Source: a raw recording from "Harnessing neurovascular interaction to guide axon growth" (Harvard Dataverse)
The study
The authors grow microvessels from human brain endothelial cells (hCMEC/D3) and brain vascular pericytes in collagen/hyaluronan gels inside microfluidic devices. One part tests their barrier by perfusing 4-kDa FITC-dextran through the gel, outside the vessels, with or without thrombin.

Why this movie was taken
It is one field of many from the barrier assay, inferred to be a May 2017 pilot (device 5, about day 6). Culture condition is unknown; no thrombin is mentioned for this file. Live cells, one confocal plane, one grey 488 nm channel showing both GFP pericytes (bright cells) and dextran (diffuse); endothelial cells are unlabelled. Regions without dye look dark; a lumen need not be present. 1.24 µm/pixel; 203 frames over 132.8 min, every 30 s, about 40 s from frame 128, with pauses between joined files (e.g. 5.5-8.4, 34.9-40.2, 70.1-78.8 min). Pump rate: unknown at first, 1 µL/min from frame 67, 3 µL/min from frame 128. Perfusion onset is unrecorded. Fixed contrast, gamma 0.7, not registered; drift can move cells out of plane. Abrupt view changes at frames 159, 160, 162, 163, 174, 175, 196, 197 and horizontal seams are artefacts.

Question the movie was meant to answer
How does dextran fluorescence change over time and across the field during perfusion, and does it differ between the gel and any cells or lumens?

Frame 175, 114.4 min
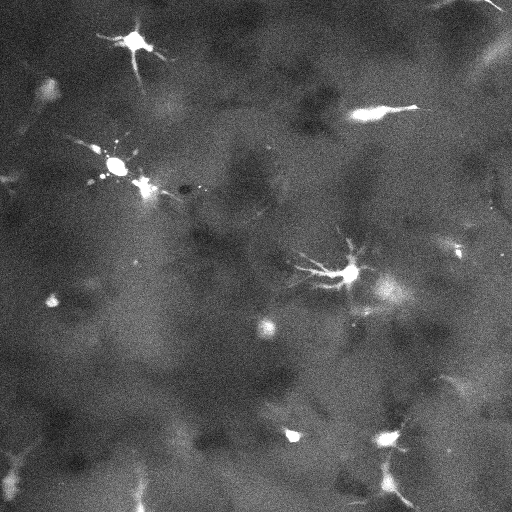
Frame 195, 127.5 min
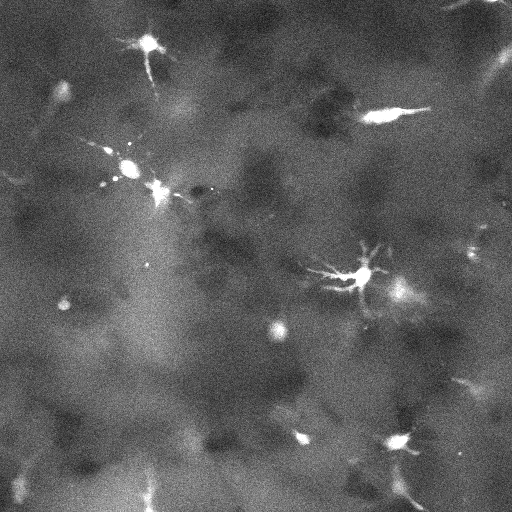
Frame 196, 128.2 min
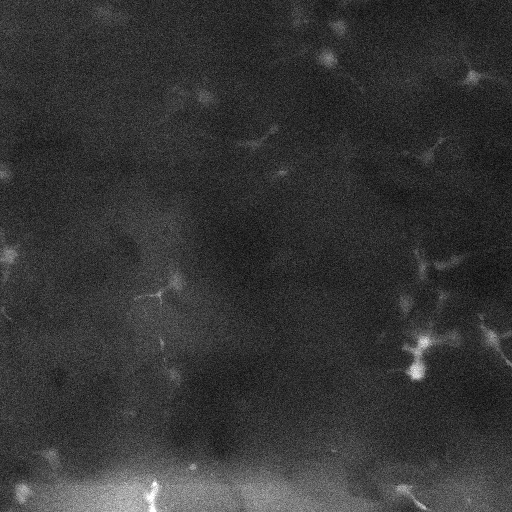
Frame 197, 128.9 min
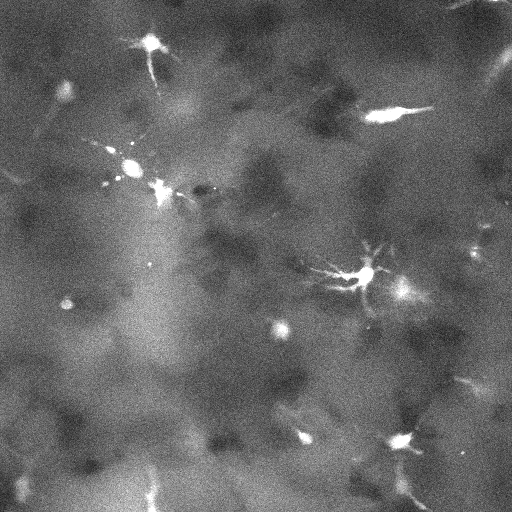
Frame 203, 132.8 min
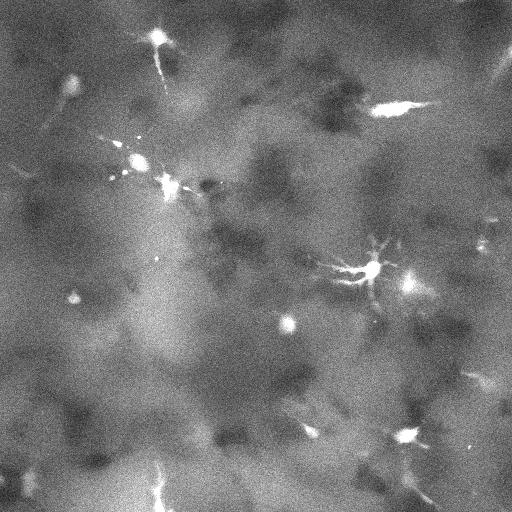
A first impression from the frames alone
A late, fast, flow-like dextran wave from the opposite side reverses the loading gradient. Seen: after near-steady signal, the side that loaded last brightens first, and the rise then crosses toward the arcing pericytes. The notes measure about 480 µm in about 3.5 min at an even pace, and similar surges in three other fields of the device. Established: diffusion of a 4-kDa dextran over that distance should take much longer and should slow with distance. Inference: bulk interstitial flow carried this wave, through a newly opened path, a gel-wall leak, or swapped or restored inlet pressure. The recorded pump rate did not change, so the fluid route into this tissue probably did. A barrier assay that assumes one-sided steady supply would misread this period.

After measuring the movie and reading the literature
Late dye front driven by fluid flow
Near the end of a two-hour recording, dye crossed one field of a cell-filled gel from the side that had filled last, at an even pace too fast for ordinary diffusion, probably because the way fluid reached the gel changed and not because of the cells.

What cannot be tested comes first. The cause is unrecorded: there are no pump, pressure or handling logs, no beads, no depth series. All four device-5 fields come from one device in one session, so this is one event.

What is seen: in field 07 dextran first entered from the right, reaching the left about 12 min later. Much later, the right side lost about 10% of its signal while the left climbed. The rise then crossed in order through 16 of 16 columns, ending at 2.06 times its earlier level on the left and 1.27 at the right edge. Its pace was 73-81 um/min, so 480 um takes about 6 min, not 3.5. Arrival follows distance and not distance squared (squared error 0.12 against 5.98), in both halves of the field and without registration.

Could the processing have made it? Gain cannot, since one field rises and falls together and a region outside the gel in field 10 stays nearly dark. Joining files across pauses hides the exact start but not the order. Sideways drift of 19-30 um is too small. Dividing by the 112-115 min image removes shading but also removes true starting differences. A single plane cannot exclude dye arriving from above or below. A focus shift could add to the dip.

The surge appears in 4 of 4 fields, from about 117-121 min. Left-to-right order appears in 3 of 4. A contrast that separates flow from diffusion with a clear margin appears in 1 of 4. In field 07 flow at 1.1-1.3 um/s fits better (0.044-0.049) than diffusion, even with an implausible D of about 500 um2/s (0.084). In field 10 both fit equally, though diffusion would need D of about 1,400. In field 18 arrival is not linear. Field 14 brightens almost at once. Without registration the field 07 fits no longer differ.

I therefore keep a narrower claim: delivery to this device changed (90%), and bulk flow probably carried the dye across field 07 (70%). Delivery along a slit outside the plane is the main rival. A changed fluid route is inferred; a freed line, refill, leak or handling would all serve, and the file gap and sample movement hint at handling.

The speed is ordinary beside the paper's 3 um/s culture flow. The passages read report a 30-min test at 2 uL/min and no such wave. Reading flow from a dye front is established (PMC8969162). What remains is a warning for these pilot files: after about 115 min, supply is neither steady nor, in fields 07 and 10, from the side that loaded first. Nothing here concerns pericytes, vessels or barrier function.

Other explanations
1. Dye spreads along a slit beside, above or below the plane and then enters the plane (out-of-plane delivery): about 25% for field 07 and the leading reading for field 14, which rises all at once. Against in field 07: ordered front and preceding dip.

2. Pure in-plane diffusion from a newly filled left side: under 5%. At D of 150, rms is 0.136, 0.143, 0.465 and 0.148 in fields 07, 10, 18 and 14; free fits need D of about 500 to 3,500. But those fits take the left strip as the only source, and D for this gel was assumed, not measured. The first reader's 'much longer' is overstated: L2/2D for 480 um at D of 150 is about 13 min against 6 min.

3. Gain, laser or display change: under 2%.

4. Focus or stage drift: real, 19-30 um, but the front crosses about 600 um. It may add to the 10% dip; a z shift was not measured.

5. Cells or vessels altering the gel: under 5%; untested, with nothing specific for it.

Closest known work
Nearest: PMC8969162 (opened). Dye movement across pressurised mouse aortic wall is fitted with a 1D advection-diffusion equation, 0.23-0.40 um/s. Same: interstitial flow read from a dye front. Differs: tissue, controlled pressure, no unplanned reversal. Left as new: only that an unplanned late surge, reversing the first loading direction in two fields, occurred in this device.

PMC7617951 (opened): advective-diffusive gradients in collagen on a chip, Peclet -10 to +10. Same: flow through collagen shapes the dye profile. Differs: steady, deliberate.

PMC6379421 (source, opened): same assay type; no late wave in passages read.

PMC7281095 and PMC10673418 (not opened, abstracts only): air and PDMS compliance delay syringe-pump flow; a possible mechanism.

PMC6391837 (opened): used 2000-kDa dextran, so gives no D for 4 kDa; the 50-200 um2/s range is my assumption.

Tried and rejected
Gel being pushed by flow as proof of flow: rejected, since the gel border in field 10 moves about 15 um with the cells. One wave speed for the device: rejected; 186-215 um/min in field 10, 148-209 in field 18 (poor line), no usable direction in field 14, stage positions unknown. An immediate response to the pump step: gel slopes did not jump from 1 to 3 uL/min (field 10 left 0.90 to 1.21 per min; field 07 little changed), against 9.95 at 116-121 min. A switch in velocity within field 07: no clear gain. Flow fits as a general result: withdrawn after a check, as only field 07 separates flow from free diffusion with a clear margin. Saturated late plateaus in fields 10 and 14 were not interpreted.

